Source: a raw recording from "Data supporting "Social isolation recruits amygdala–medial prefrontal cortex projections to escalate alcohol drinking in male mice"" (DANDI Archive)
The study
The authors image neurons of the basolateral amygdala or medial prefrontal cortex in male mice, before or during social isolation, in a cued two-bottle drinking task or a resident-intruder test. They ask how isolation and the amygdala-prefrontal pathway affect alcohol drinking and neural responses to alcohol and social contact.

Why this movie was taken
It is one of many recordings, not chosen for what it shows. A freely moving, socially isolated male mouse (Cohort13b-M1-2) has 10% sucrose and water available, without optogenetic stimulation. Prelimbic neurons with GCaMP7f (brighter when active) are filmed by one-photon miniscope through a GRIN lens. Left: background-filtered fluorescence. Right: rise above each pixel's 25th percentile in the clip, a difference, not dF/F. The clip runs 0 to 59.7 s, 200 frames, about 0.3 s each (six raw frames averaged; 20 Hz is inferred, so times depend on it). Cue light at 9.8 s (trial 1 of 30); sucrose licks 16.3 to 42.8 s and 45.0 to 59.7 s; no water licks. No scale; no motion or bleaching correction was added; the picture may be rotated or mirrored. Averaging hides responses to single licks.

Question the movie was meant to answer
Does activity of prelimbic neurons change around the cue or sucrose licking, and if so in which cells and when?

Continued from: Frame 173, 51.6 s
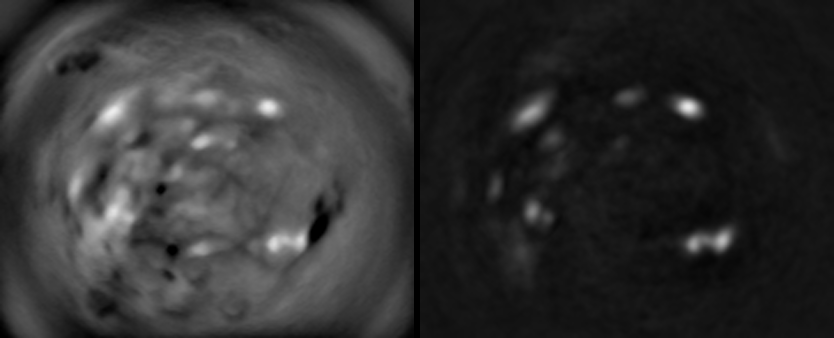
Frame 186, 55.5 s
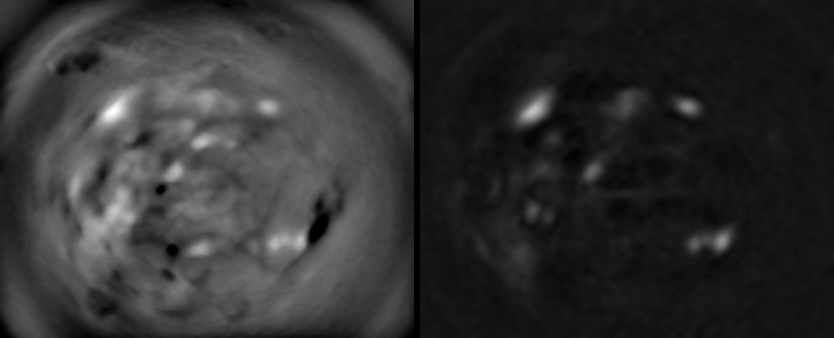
Nine to ten seconds after licking resumes, prelimbic activity shifts again as new signals switch on while most active cells taper. A broad patch spreads by 54.3 s over the fading small source between the compact cell and the brightest elongated source, then eases slightly by 55.5 s. Its breadth and different centre suggest out-of-focus cells or neuropil rather than that source firing again. Nearer the field centre, a compact source is faint at 54.9 s and clear by 55.5 s, a fast onset that fits a fresh spike burst. The small vessel beside it holds position, so movement is unlikely to have created it.

The compact cell fades steadily and the vessel-side pair more slowly, through dwindling spiking, slow calcium clearance or both. The elongated source that rose near 50 s stops climbing by about 53 s and dips. From about 55.2 s the overlapping cell that dominated near 33 s starts to brighten, already clearly by 55.5 s. The tissue hardly moves, so this is probably a separate neuron taking over from its neighbour. These late changes during uninterrupted licking fit ongoing turnover or evolving consumption, not renewed sucrose contact.

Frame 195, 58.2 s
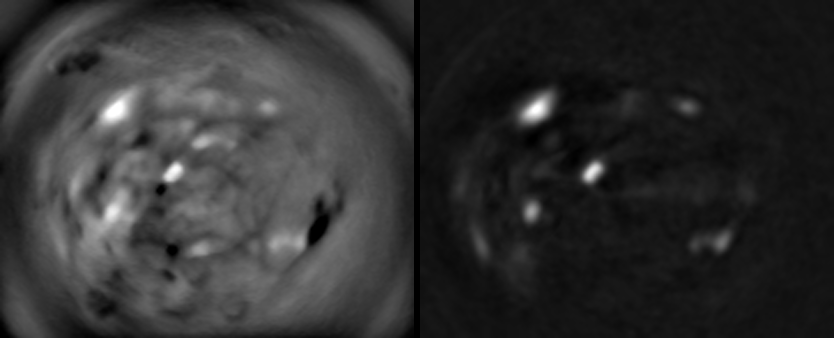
Between about 11 and 13 s after licking resumes, prelimbic activity builds again in a few separated cells while the rest taper. The elongated cell that had dominated near 33 s keeps climbing through about 57.6 s, becoming the brightest, then eases slightly. The compact central cell dips briefly, climbs steeply from 56.4 to 57.6 s and then begins to ease, so its first brief burst is followed by a larger episode of probably repeated spiking.

The narrow field-edge source that was active near 26 and 31 s rises again by about 55.8 s, peaks near 57.3 s and stays raised. In the cluster, the cell that brightened just after licking resumed rises sharply between 57.6 and 58.2 s while its close neighbour fades, so movement is an unlikely cause.

The compact lick-onset cell, the vessel-side pair and the broad patch keep fading. The decline of the compact and vessel-side cells during continued licking shows that their activity does not simply track consumption; a response to the start of drinking would fit better. The overlapping climbs could share input, but their staggered onsets also fit ongoing turnover.

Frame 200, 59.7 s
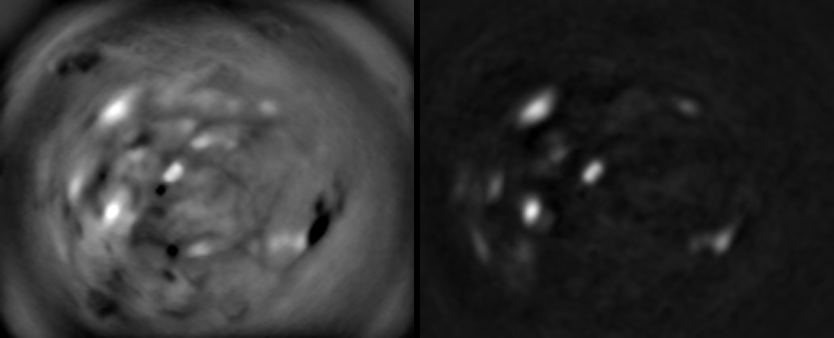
Prelimbic activity passes to the cluster cell as the clip ends, with drinking still under way. This cell climbs steadily from 58.2 s to the end and becomes the brightest, which suggests repeated spiking. The bright elongated cell and the compact central cell fade slowly, and the compact lick-onset cell keeps waning.

A blurred source between the first two fading cells emerges by 58.5 s and persists; it lies where one appeared in the pause near 44.7 s, so the same cell has probably fired again. Nearer the field edge, the elongated cell of the lick-onset group brightens from about 58.5 s to the end, well into the bout. The vessel-side signal dims and then partly recovers only in the last frame, where a streak along the vessel edge suggests slight movement.

Across the clip, no prompt shared cue response appeared. The compact, elongated and vessel-side cells were quiet before drinking and rose within about two seconds of licking starting in both bouts, which makes them the best candidates for a link to starting to drink. The compact and elongated cells also rose in mid-bout, so the link is neither exclusive nor proven by one trial.

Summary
Prelimbic neurons fire when excitatory input outweighs local inhibition; calcium then enters and brightens GCaMP7f. Only a few cells stood out at a time, and they kept changing. Before the cue, two neighbouring cells dominated, with staggered rises and falls (0 to 9 s). The cue at 9.8 s brought no prompt shared rise; one of the pair rose again from 11.7 s and peaked near 14 s, before drinking. Around the first lick, a compact cell, a smaller one and an elongated one brightened together (16.5 to 17.1 s); a vessel-side cell followed from 18.3 s. From 20 to 42 s, activity moved through cluster cells and others nearby during steady licking, and the compact cell rose again near 35 s. Near the bout's end, two more cells switched on (41 to 43 s), and most signals eased during the pause. After licking resumed at 45.0 s, the elongated, compact and vessel-side cells rose again (45.3 to 49 s). By 57 to 59.7 s, a cell active earlier near 33 s, a central cell and a cluster cell dominated. Rises lasting seconds probably reflect repeated spiking; the slow falls may be partly calcium clearance.

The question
Partly. Activity clearly changed, in different cells at different times. No prompt shared cue response is visible; the 14.1 s peak follows the cue by four seconds and resembles an earlier surge. Near first licking, the compact, smaller and elongated cells rose from 16.5 to 16.8 s and the vessel-side cell from 18.3 s (frames 17.1 and 21.0 s). After licking resumed, the elongated cell rose from 45.3 s and the compact and vessel-side cells from about 46.5 s, the last with a partner (frames 47.1 and 48.9 s); a repeat of the smaller cell could not be separated from its bright neighbour. The pattern at the second lick onset resembles that at the first more closely than any other moment well separated from it. Frames 0.0 and 35.7 s show turnover before the cue and during steady licking, including the compact cell in mid-bout. One trial without water licks cannot separate sucrose, movement and chance.

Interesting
1. The compact, elongated and vessel-side cells were quiet before drinking and rose within two seconds of each bout's start, in a different order. They may signal the start of consumption. I am fairly confident that the same places recur, but not of the cause: the compact and elongated cells also rose in mid-bout, and blood absorption could affect the vessel-side signal. In rats, many medial prefrontal neurons change firing around licking bouts (PMC3622888). Align all 30 trials, compare water, and record a calcium-independent reference signal.

2. Touching cluster cells rose together at 34.8 to 35.7 s, then diverged, and one of them rose five times, near 21, 27, 35, 45 and 58 s. Changing shared input or local inhibition could cause this. I am fairly confident of the divergence and the returns, but not of their mechanism. Separate the cells by demixing, test correlations against shuffled timing, and silence interneurons.

3. Nearly every cell faded along a smooth curve with a half-time of about 2.5 to 7 s, with and without licking. Slow calcium clearance in strongly active cells, dwindling spiking, or both could cause this, so long brightness need not mean long firing. I am fairly confident of the pattern; the inferred frame rate sets its absolute times. Record spikes and fluorescence together, or infer spiking from faster single-cell recordings, and look for repeated sequences across trials and rest.

